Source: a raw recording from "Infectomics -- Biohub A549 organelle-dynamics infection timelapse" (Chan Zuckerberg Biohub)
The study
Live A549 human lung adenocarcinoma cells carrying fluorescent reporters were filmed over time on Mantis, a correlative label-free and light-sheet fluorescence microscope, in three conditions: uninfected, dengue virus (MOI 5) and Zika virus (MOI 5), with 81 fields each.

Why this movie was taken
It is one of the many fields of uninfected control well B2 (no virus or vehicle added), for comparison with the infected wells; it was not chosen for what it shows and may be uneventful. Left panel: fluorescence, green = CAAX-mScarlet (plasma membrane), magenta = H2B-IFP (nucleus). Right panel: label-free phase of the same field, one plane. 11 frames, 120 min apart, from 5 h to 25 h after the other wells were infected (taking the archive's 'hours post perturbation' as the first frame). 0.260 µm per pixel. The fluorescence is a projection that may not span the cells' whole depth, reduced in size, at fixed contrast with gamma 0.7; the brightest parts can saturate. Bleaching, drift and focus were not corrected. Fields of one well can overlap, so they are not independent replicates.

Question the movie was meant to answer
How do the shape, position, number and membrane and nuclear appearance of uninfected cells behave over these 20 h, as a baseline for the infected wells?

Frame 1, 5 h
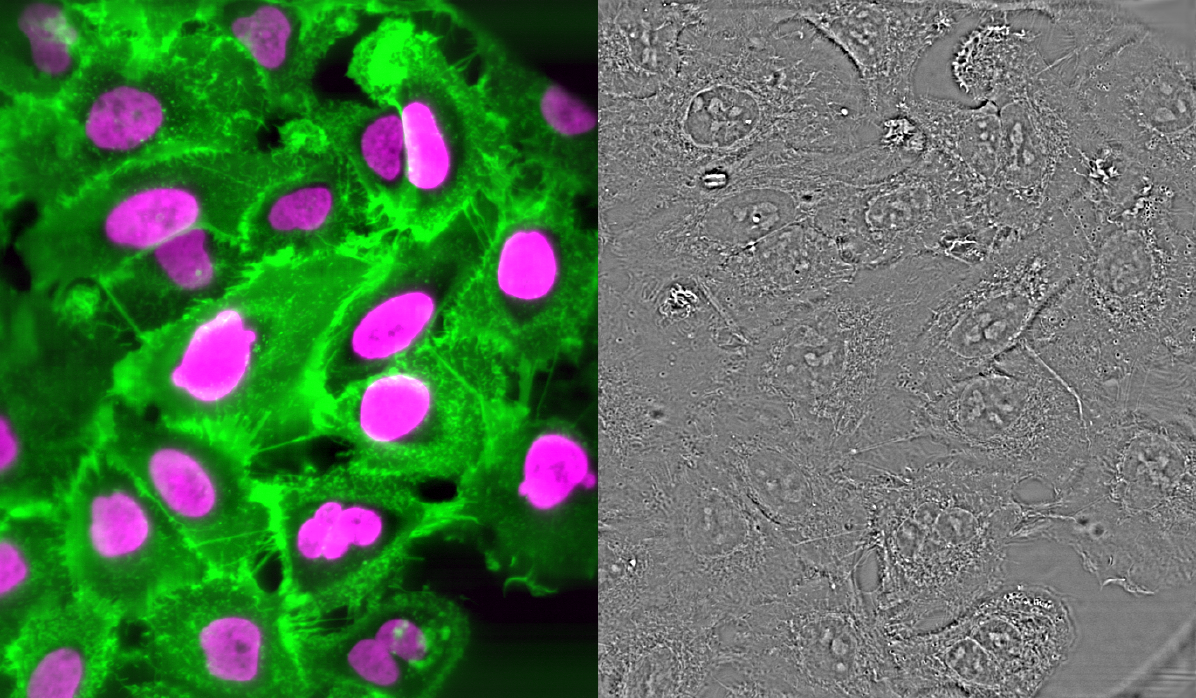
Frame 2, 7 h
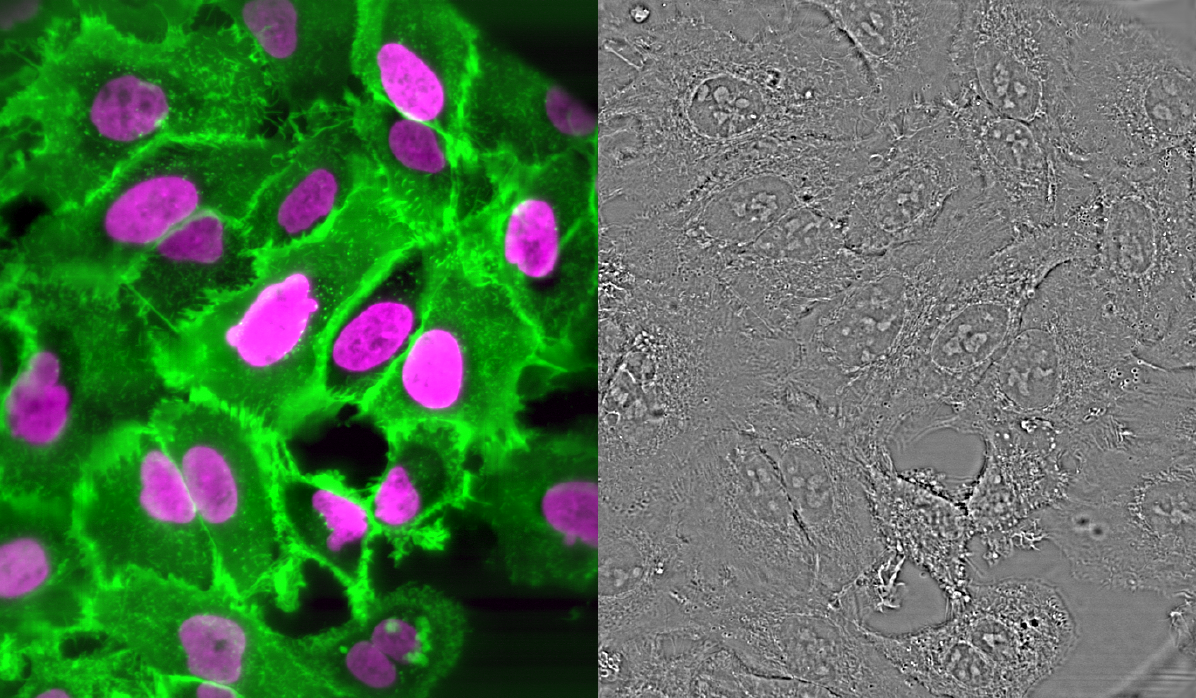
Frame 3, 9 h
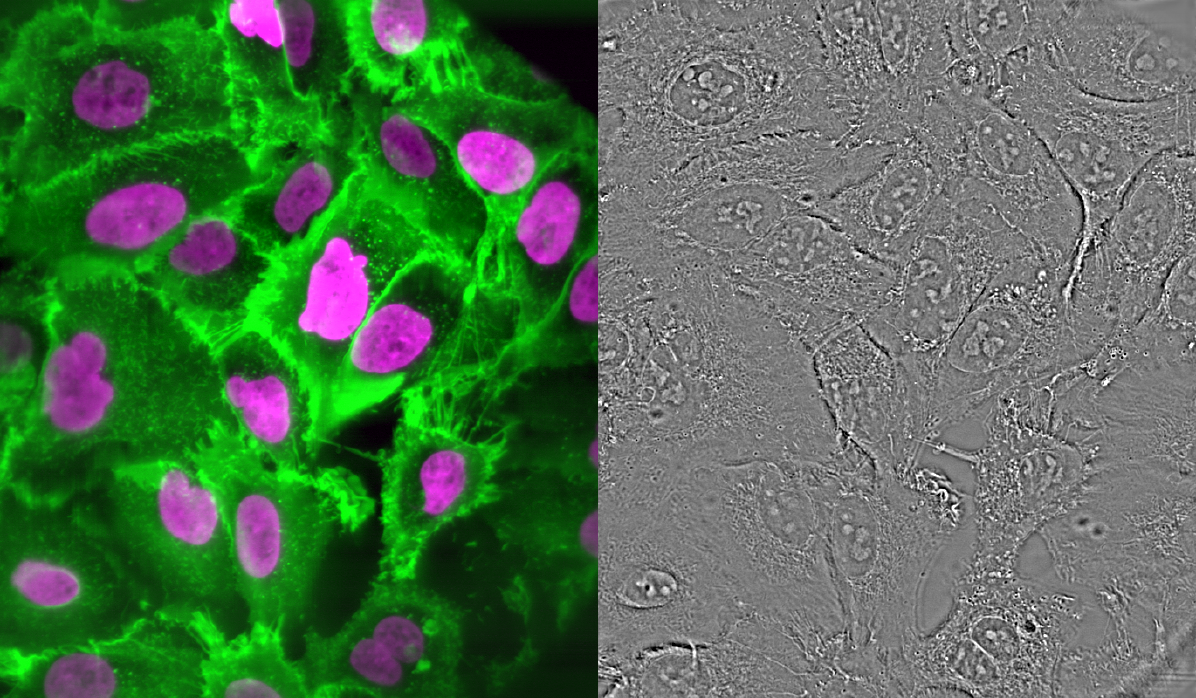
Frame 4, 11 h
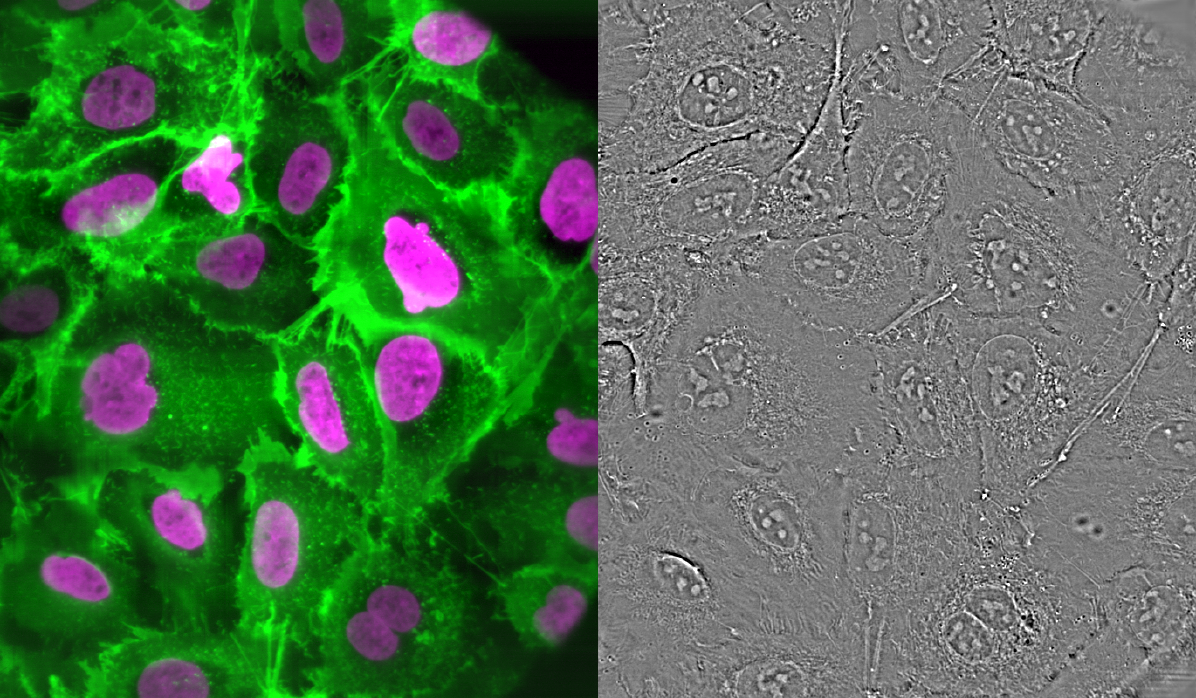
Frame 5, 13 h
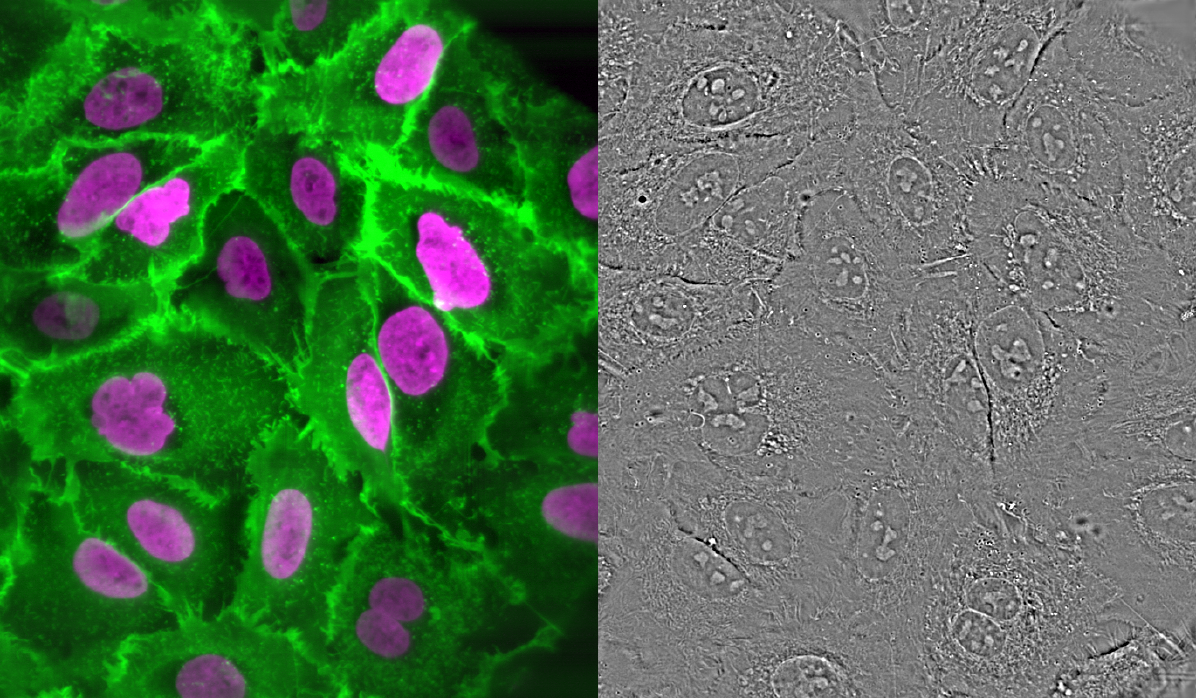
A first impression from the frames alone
H2B thread persists for many hours on a daughter of a probably faulty division while its nucleus recovers a smooth outline. Seen: a three-lobed nucleus at 5 h is replaced by two small jagged nuclei at 7 h. A thin H2B thread curls from the right one at 9 h, extends from the left one at 11 h, and a length is still reported on the left nucleus at 25 h. Over the same period that nucleus goes from jagged to spindle, teardrop and oval, then back to a tapered spindle. Known: chromatin bridges can persist through interphase and be stretched by migration. Inference: the bulk nuclear outline is plastic and recovers, while a local chromatin extension outlasts it. The thread may also act as a tether that sets the direction of tapering. Its far end was never followed, the mitosis was not caught, and the cell identities rest on 2 h steps.

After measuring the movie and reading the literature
A DNA thread outlasts an uninfected cell's division
In an untreated lung cancer cell culture, one nucleus, probably the product of a faulty division, became smooth in outline but carried a thin DNA thread in every image from 11 h to the end of filming at 25 h.

When a cell divides with chromosomes still joined, a strand of chromatin can link the two nuclei. The first reader suspected this in an uninfected A549 cell. What cannot be tested comes first: the mitosis falls between frames, there is no z-stack or bridge marker, and no frame shows red signal unbroken from nucleus to nucleus. The thread is seen; its origin is inferred.

At 5 h a flat cell holds one lobed nucleus; at 7 h two compact, jagged nuclei of about half its area lie in two cells. No thread shows at 7 h. At 9 h a curled H2B thread leaves the right nucleus; from 11 h to 25 h one leaves the left nucleus in 8 of 8 frames. After removing membrane bleed-through and taking the best direction from every other nucleus, none matched the thread in 7 of 8 frames; at 13 h 2 of 19 did. A random-path null also gave 7 of 8, with 17 h borderline. The thread's ends were placed by eye, which favours it.

At 11 h the thread heads for the other daughter, and a faint continuation follows a membrane strand to that cell, where bleed-through could explain it. Visible length falls from about 37 µm at 13 h to 12-19 µm later. Breakage and recoil could do that; so could fading or a thread leaving the projected depth. The projection can hide parts and superimpose layers, but is unlikely to keep one thread attached to a moving nucleus over eight frames. Display gamma and saturation affect nuclear sums, not the thread's presence.

The nucleus smooths from solidity 0.894 to 0.978. That is ordinary: three jagged nuclei with no thread identified also became smoother. The idea that the thread steers the taper is not supported: overall thread direction is no better aligned than chance and does not follow elongation.

A second uninfected field has a plain nucleus-to-nucleus bridge, and a Zika field a thread in one frame: 2 of 5 movies opened. Bridges thus occur without infection here, but these fields give no rates, and the automatic detector was too insensitive.

The nearest paper opened, PMC7347108, already reports bridges that persist into interphase, stretch as cells migrate and leave stubs. Elongation along bridges is in PMC12528419. What remains is one apparently spontaneous case in A549. The record has no paper.

Verdict: a real thread in one tracked cell, most likely an ordinary persistent chromatin bridge or its stub (about 80%). A z-stack and 5-10 min imaging with a BAF or lamin marker would decide.

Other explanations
1. Membrane bleed-through or retraction fibre: about 4% for the part near the nucleus. For: faint membranes show in red; green or phase lines run along some outer parts. Against: survives 5% green subtraction in 7 of 8 frames. Outer parts may be mixed.
2. Interphase nuclear tail drawn out by migration, no faulty division: about 10%. For: mitosis unseen, no thread at 7 h, spurs on other nuclei. Against: reaches over 30 µm, lasts 14 h, and the presumed sister has a thread too.
3. The 5 h cell was lobed or binucleate and split without a new mitosis: about 10%, overlapping the main explanation because it could leave a bridge. For: flat at 5 h with nuclear outlines in phase. Against: two compact jagged nuclei at 7 h look like early G1.
4. Identity swap at the left daughter's 7-9 h step: about 12%, also overlapping. It would break the link to this division but not the thread at 11-25 h.
5. Projection overlap: a thread above or below the nucleus could seem attached. About 3%: attachment recurs at 8 of 8 frames while the cell moves about 200 pixels.

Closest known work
Nearest: PMC7347108 (opened, passages). Same: bridges persist many hours into interphase (median about 10 h after mitosis), stretch up to hundreds of µm as cells migrate, and leave stubs. Differs: induced bridges seen with GFP-BAF, RPE-1 among the lines; large numbers. Left as new: only one apparently spontaneous case in uninfected A549, plus a second bridge in the same well.
PMC12528419 (opened, passages). Same: nuclei with bridges are under tension and elongated parallel to them, less after breakage. Differs: late cytokinesis, quantified; alignment here is weak.
PMC8505897 (opened, passages). Same: some bridges remain into the next interphase; fibres retract after breakage. Differs: CRISPR-induced.
PMC2851613 (opened, passages). Same: H2B time-lapse, bridges becoming buds and micronuclei. Differs: HeLa under replication stress.
PMC8160109 (abstract only): review of bridge origins and breakage.
One A549-specific search gave no live-imaging report of spontaneous bridges.

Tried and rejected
Automatic spur detector on six movies: caught the left nucleus's thread in 3 of 8 frames and gave false hits at touching or dim nuclei; not used for rates.
Tether test: overall direction no better than chance, no relation to aspect ratio; steering dropped.
Unbroken red line at 9 h: 1-2 grey levels, near predicted bleed; not claimed.
H2B halving: 3308 before, 1591 + 1486 after, but 65% saturation at 5 h makes it weak.
Unequal inheritance (2208 against 1355 at 9 h): saturation, uneven light and focus not excluded; dropped.
Outline recovery as a special feature: dropped, since nuclei with no thread identified do the same.
First run of the strict null returned nothing; a check is the simpler version.

